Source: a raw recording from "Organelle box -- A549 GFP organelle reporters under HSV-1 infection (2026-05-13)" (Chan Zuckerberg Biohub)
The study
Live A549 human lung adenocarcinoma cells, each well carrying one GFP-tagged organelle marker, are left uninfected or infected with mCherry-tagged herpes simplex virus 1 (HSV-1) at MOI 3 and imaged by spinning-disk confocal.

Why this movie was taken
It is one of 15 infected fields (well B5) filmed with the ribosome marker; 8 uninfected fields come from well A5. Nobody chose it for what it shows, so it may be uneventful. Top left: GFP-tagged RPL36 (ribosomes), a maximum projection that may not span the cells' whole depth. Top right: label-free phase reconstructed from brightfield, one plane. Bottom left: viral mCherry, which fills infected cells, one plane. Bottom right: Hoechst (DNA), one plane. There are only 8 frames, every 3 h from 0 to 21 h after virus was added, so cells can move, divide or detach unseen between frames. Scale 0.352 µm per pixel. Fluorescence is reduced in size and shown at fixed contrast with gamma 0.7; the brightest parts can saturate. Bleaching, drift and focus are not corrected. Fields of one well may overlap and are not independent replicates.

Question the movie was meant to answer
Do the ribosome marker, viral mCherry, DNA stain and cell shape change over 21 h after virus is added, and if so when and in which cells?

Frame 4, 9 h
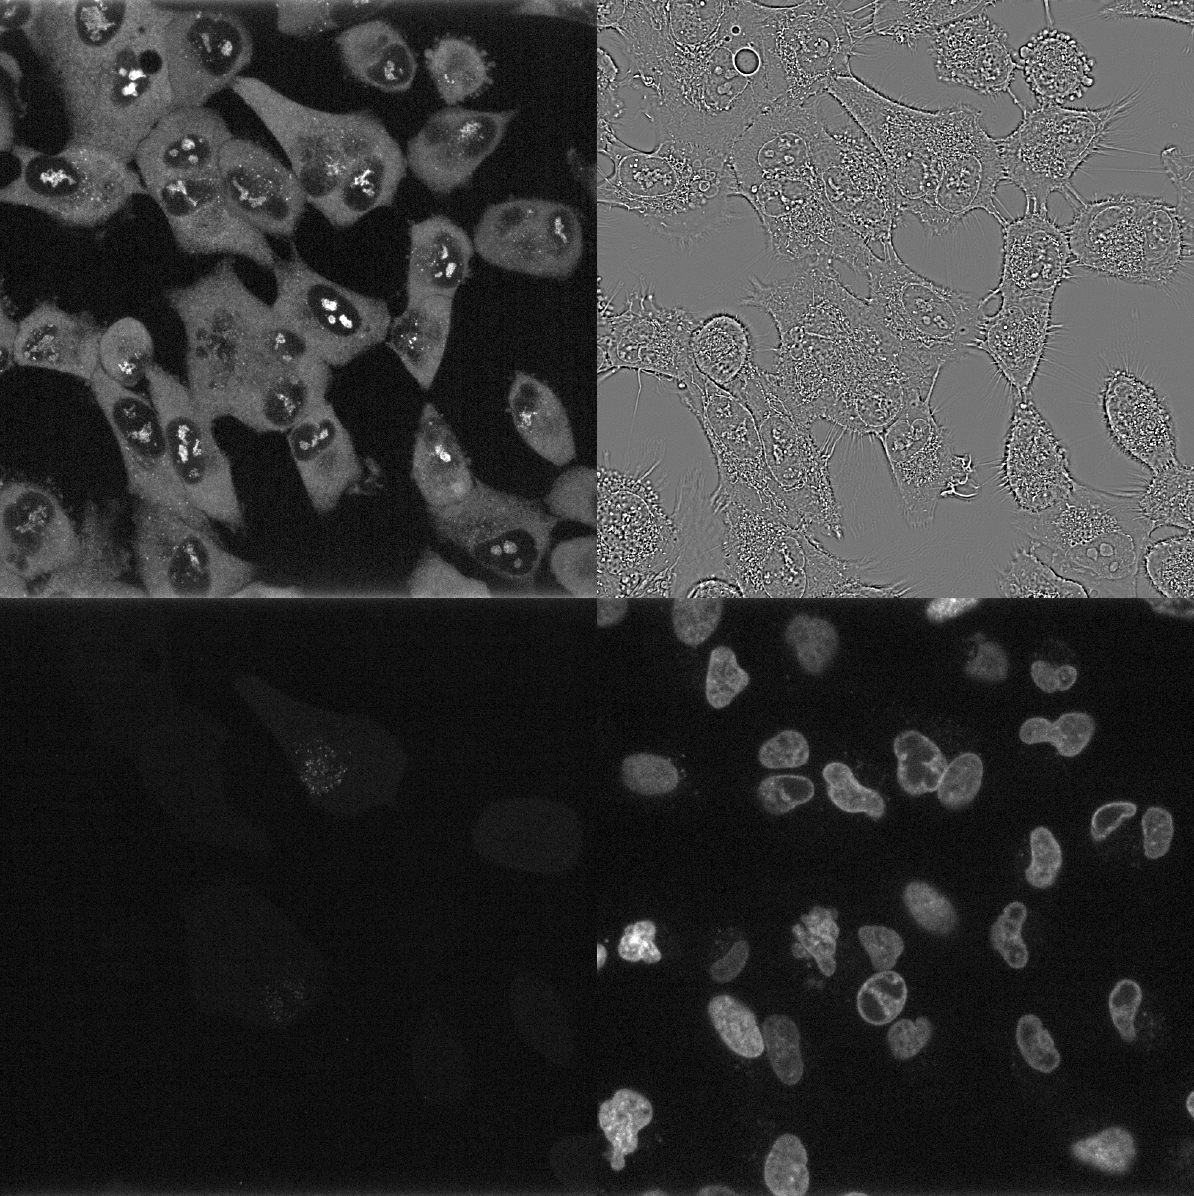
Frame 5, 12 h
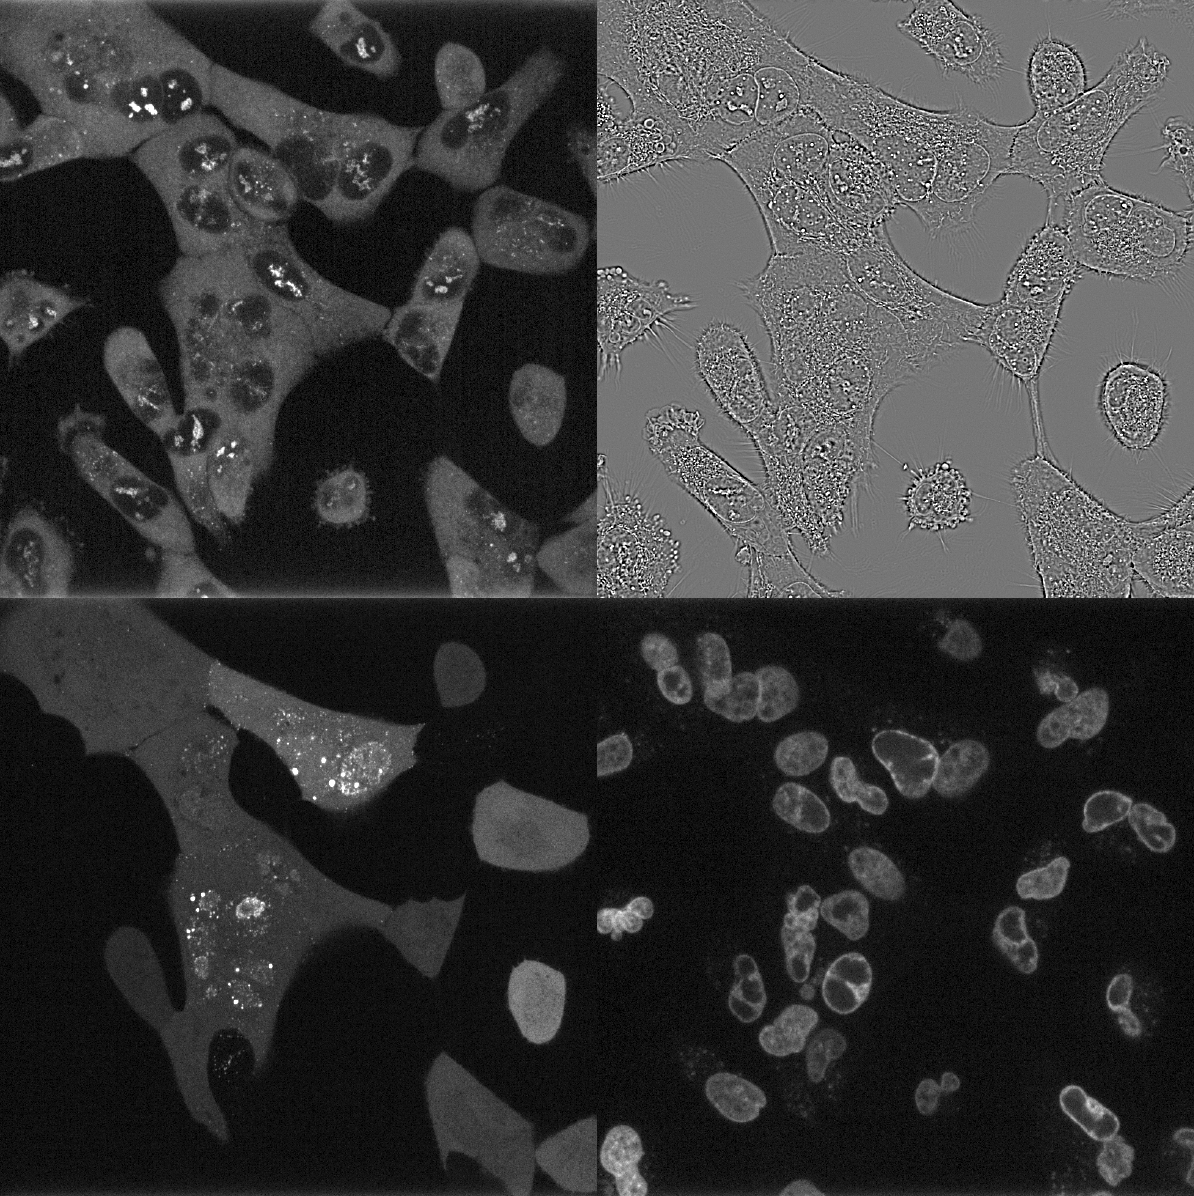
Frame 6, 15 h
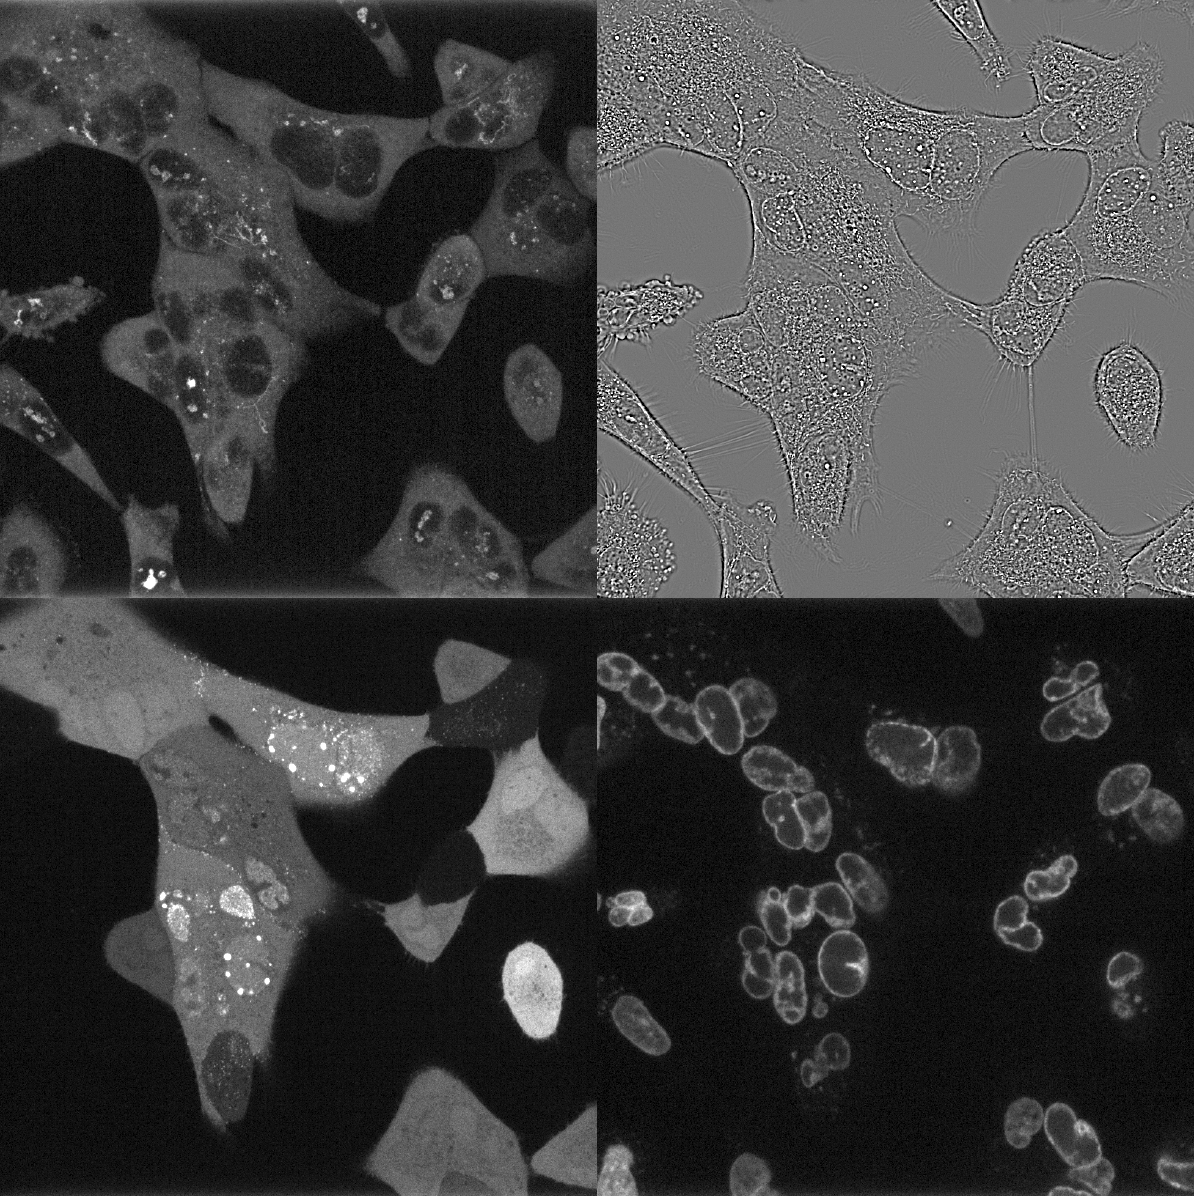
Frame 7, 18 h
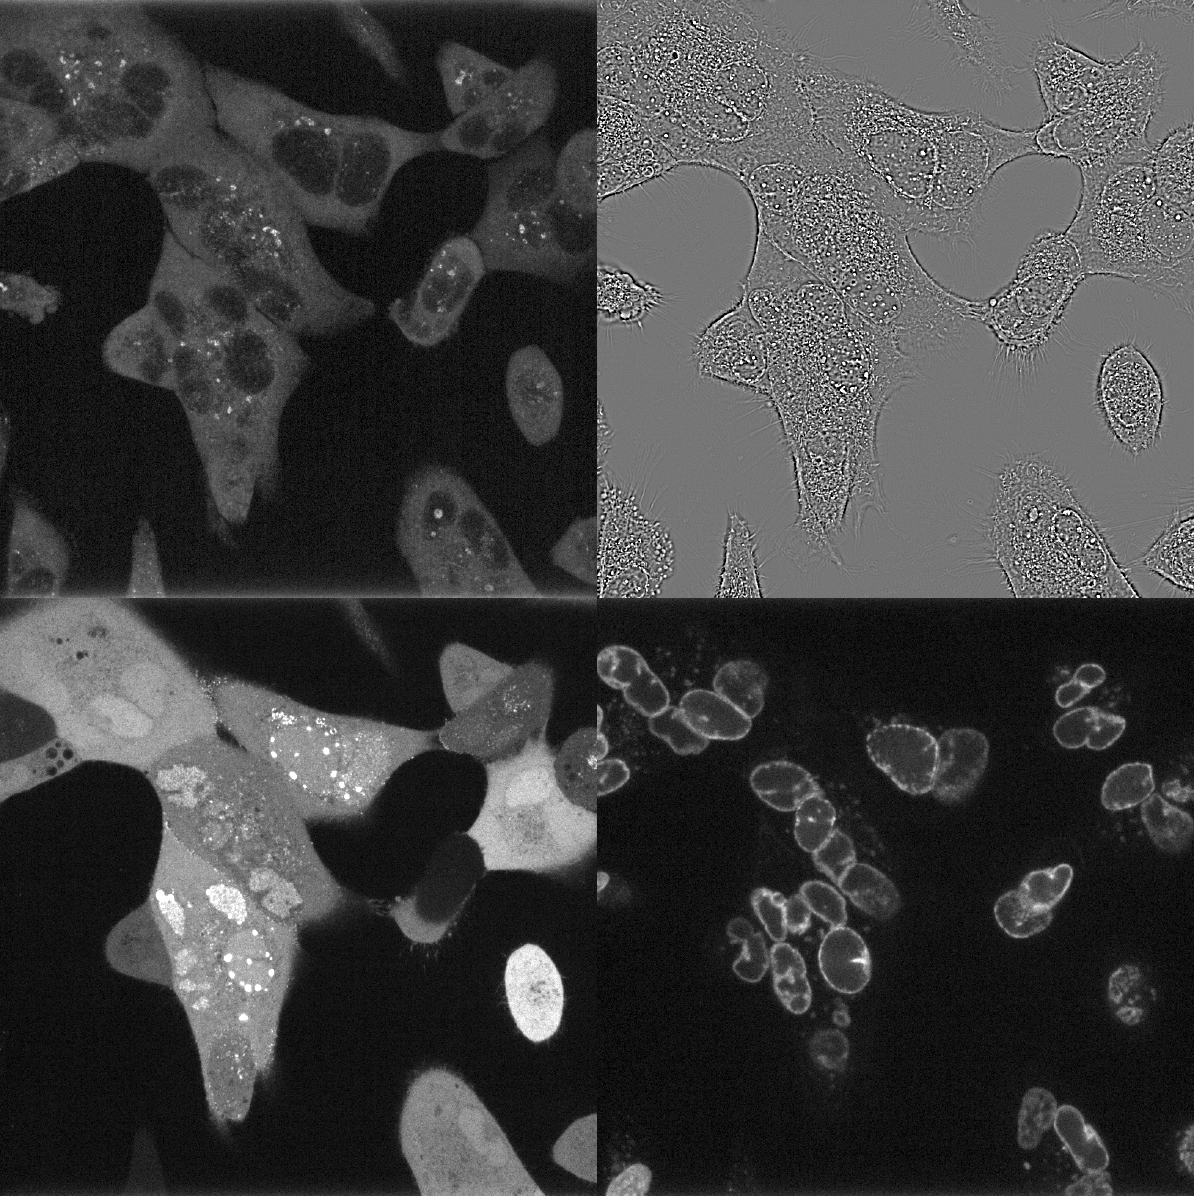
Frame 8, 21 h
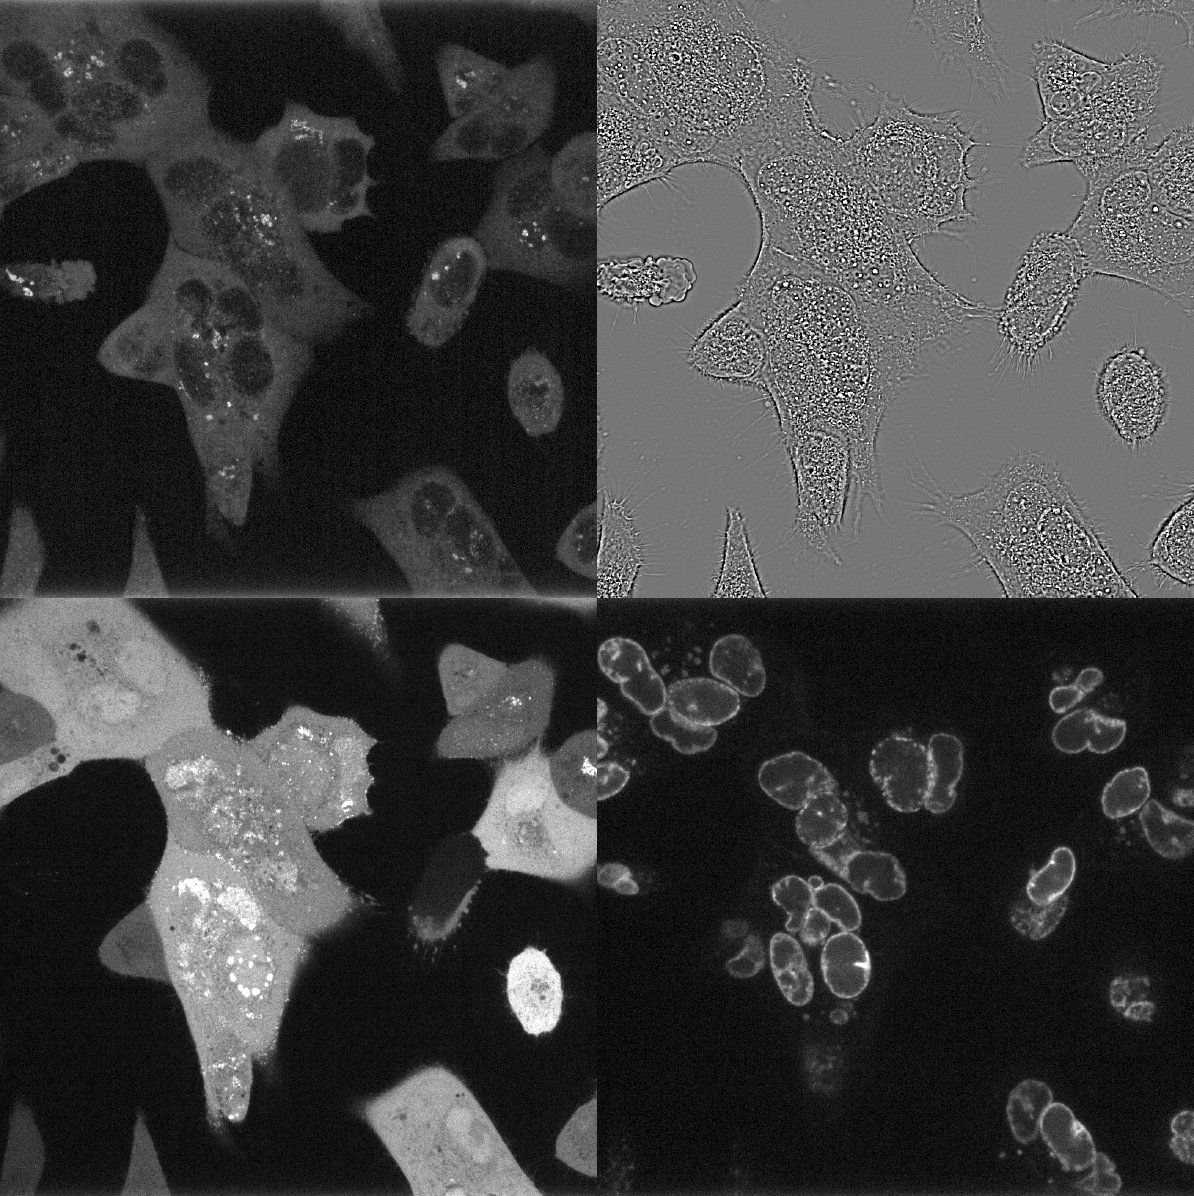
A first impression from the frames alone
A long-lived ring of discrete viral protein dots around one nucleus, while neighbours in the same cytoplasm fill with granular mCherry. Seen: from 12 to 21 h the largest nucleus keeps bright round dots spaced around its edge, while two nuclei just above fill densely with mCherry. All appear to share one cytoplasm, so supply of viral protein is probably similar and the pattern belongs to each nucleus. Inference: the dots could be capsid or tegument clusters held at the nuclear envelope (stalled egress), cytoplasmic assembly sites docked on it, or condensates pushed to the edge of a coalesced replication compartment. One plane cannot say whether they lie inside or outside the envelope.

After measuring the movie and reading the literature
Viral dots ride inside one infected nucleus
In one multinucleated herpes-infected cell, bright clumps of labelled viral protein sit mostly just inside the edge of the largest nucleus and turn with it for 9 hours, while two neighbouring nuclei fill with grains; this looks like the known clumping of viral capsid protein, but the protein and the cause were not tested.

What cannot be tested comes first: the record does not name the mCherry-tagged protein, mCherry is one plane, and there is no lamin or membrane marker. So identity, height and cause are inference.

HSV-1 copies its DNA in nuclear compartments that merge and press host chromatin into a shell. In the lower central cell, the largest nucleus was ahead at 9 h, with a chromatin shell and faint mCherry speckles. From 12 to 21 h it carried 8, 8, 10 and 12 compact dots, 67-90% near the chromatin ring against 52-56% by area; this preference is modest and absent statistically at 21 h, when more dots lie in the interior.

Which side of the envelope? Of 30 rim dot-observations, 23 lie more than 0.35 um inside the ring, 4 on it and 3 just outside; 10 others lie farther out. The majority stays inside under every channel shift tried, although an independent registration attempt failed. The dots turn as one pattern by -26, -12 and +2 degrees while the chromatin spike turns -23, -8 and -4. I infer that most are intranuclear and held in the nuclear frame.

The contrast with neighbours is partly right. Two nuclei fill with grains, two others do not. One mCherry outline and near-even cytoplasm support one shared cell. It is not unique: a second cell in this field also pairs a dotted nucleus with a grainier one, but its dots are mostly gone from the plane at 21 h. Across five cells viewed, two show the contrast, both in this field. Dots without a full ring occur in 2 of 3 other infected movies from the same well; the uninfected movie has none.

The most economical explanation is aggregation of tagged viral structural protein, probably capsid protein. Fluorescent-VP26 nuclei have been scored as grainy or aggregate (PMC3432071), and such aggregates are regarded as dead ends (PMC4664988). Stalled egress is less likely: VP26-mCherry capsids were reported not to gather at the envelope (PMC8673650). Against my reading, many cells show only diffuse mCherry. A head start might explain why nuclei differ, since both dotted nuclei were ahead at 9 h, but in B_5_4 nuclei speckled at 9 h later filled.

Could display or processing make this? mCherry is not a projection or an average, and controls lack dots. Down-sizing, gamma and saturation can round and enlarge dots and merge neighbours; a single plane can hide or drop dots and could exaggerate the contrast. Three-hour gaps hide exchange.

What is left beyond PMC3432071 is a live ring followed for 9 h in one nucleus, beside filled neighbours. A VP5 stain, lamin label and z-stack would settle it.

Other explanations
1. Capsids stalled at the envelope, about 12%. For: rim position, some dots on the ring. Against: interior dots, most centres inside the ring; PMC8673650 reports no capsid accumulation at the envelope. Resolution (0.35 um pixel) leaves room.
2. Cytoplasmic sites docked on, above or below the nucleus, about 10%. For: 5-10 dot-observations outside the ring, cytoplasmic clusters by the second nucleus, a faint GFP band along the spike at 15 h that could be an envelope fold. Against: most dots inside; rigid co-rotation, though an attached structure could turn too.
3. Chaperone-rich (VICE) foci capturing tagged protein, about 10%, overlapping the main reading. VICE domains form by 2-3 h and hardly change (PMC2752995); these signals appear at 9-12 h.
4. Artefact of bleed-through, hot pixels or display: rejected (no peaks in control, no matching GFP/Hoechst spots, moves with nucleus). Saturation affects size.
5. Separate cells: under 10%; no membrane marker.
6. The contrast is a focal-plane effect (nuclei cut at different heights): about 10% for the dotted/grainy difference; not testable with one plane, though it lasts 9 h.

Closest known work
NEAREST: PMC3432071 (opened): HSV-1 with fluorescent VP26; nuclei scored none, single, grainy or aggregate; aggregates hold capsid proteins and often no capsids. Same: both patterns. Different, in the passages read: fixed cells, not followed over time, no comparison of nuclei in one cytoplasm. What is left as new: one live ring tracked for 9 h and turning with its nucleus beside grain-filled nuclei.
PMC4664988 (opened): review and PRV data; assemblons are dead-end capsid-protein aggregates, fewer with monomeric tags.
PMC8673650 (passages): live VP26-mCherry HSV-1 with Hoechst; capsids in chromatin-empty regions, no build-up at the envelope; seconds-long tracking in Vero cells.
PMC2752995 (passages): VICE chaperone foci beside replication compartments.
PMC6832731, PMC5473834, PMC5378911 (abstracts only): chromatin margination and capsid egress.
PMC12262588 (abstract only): HSV-1 fluidises the nucleus and permits condensate growth.

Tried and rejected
Global mCherry-Hoechst registration from whole fields failed (solutions ran to the search limit and disagreed), so the 1-2 px right shift fitted on the large nucleus is unvalidated; the side-of-ring result was instead repeated under four shifts. First ring tracer was caught by the chromatin spike and replaced by ellipse fits. The 15-h cytoplasm box in a check lay outside the cell, so only nucleus-to-nucleus ratios are used. The census cannot tell grains from dots and splits nuclei; used for the control and to find candidates. An unstable ellipse for the second nucleus made its dots seem to straddle the edge; the overlays show most large ones at or inside it. A head-start rule was tested by eye and has a counterexample (B_5_4).

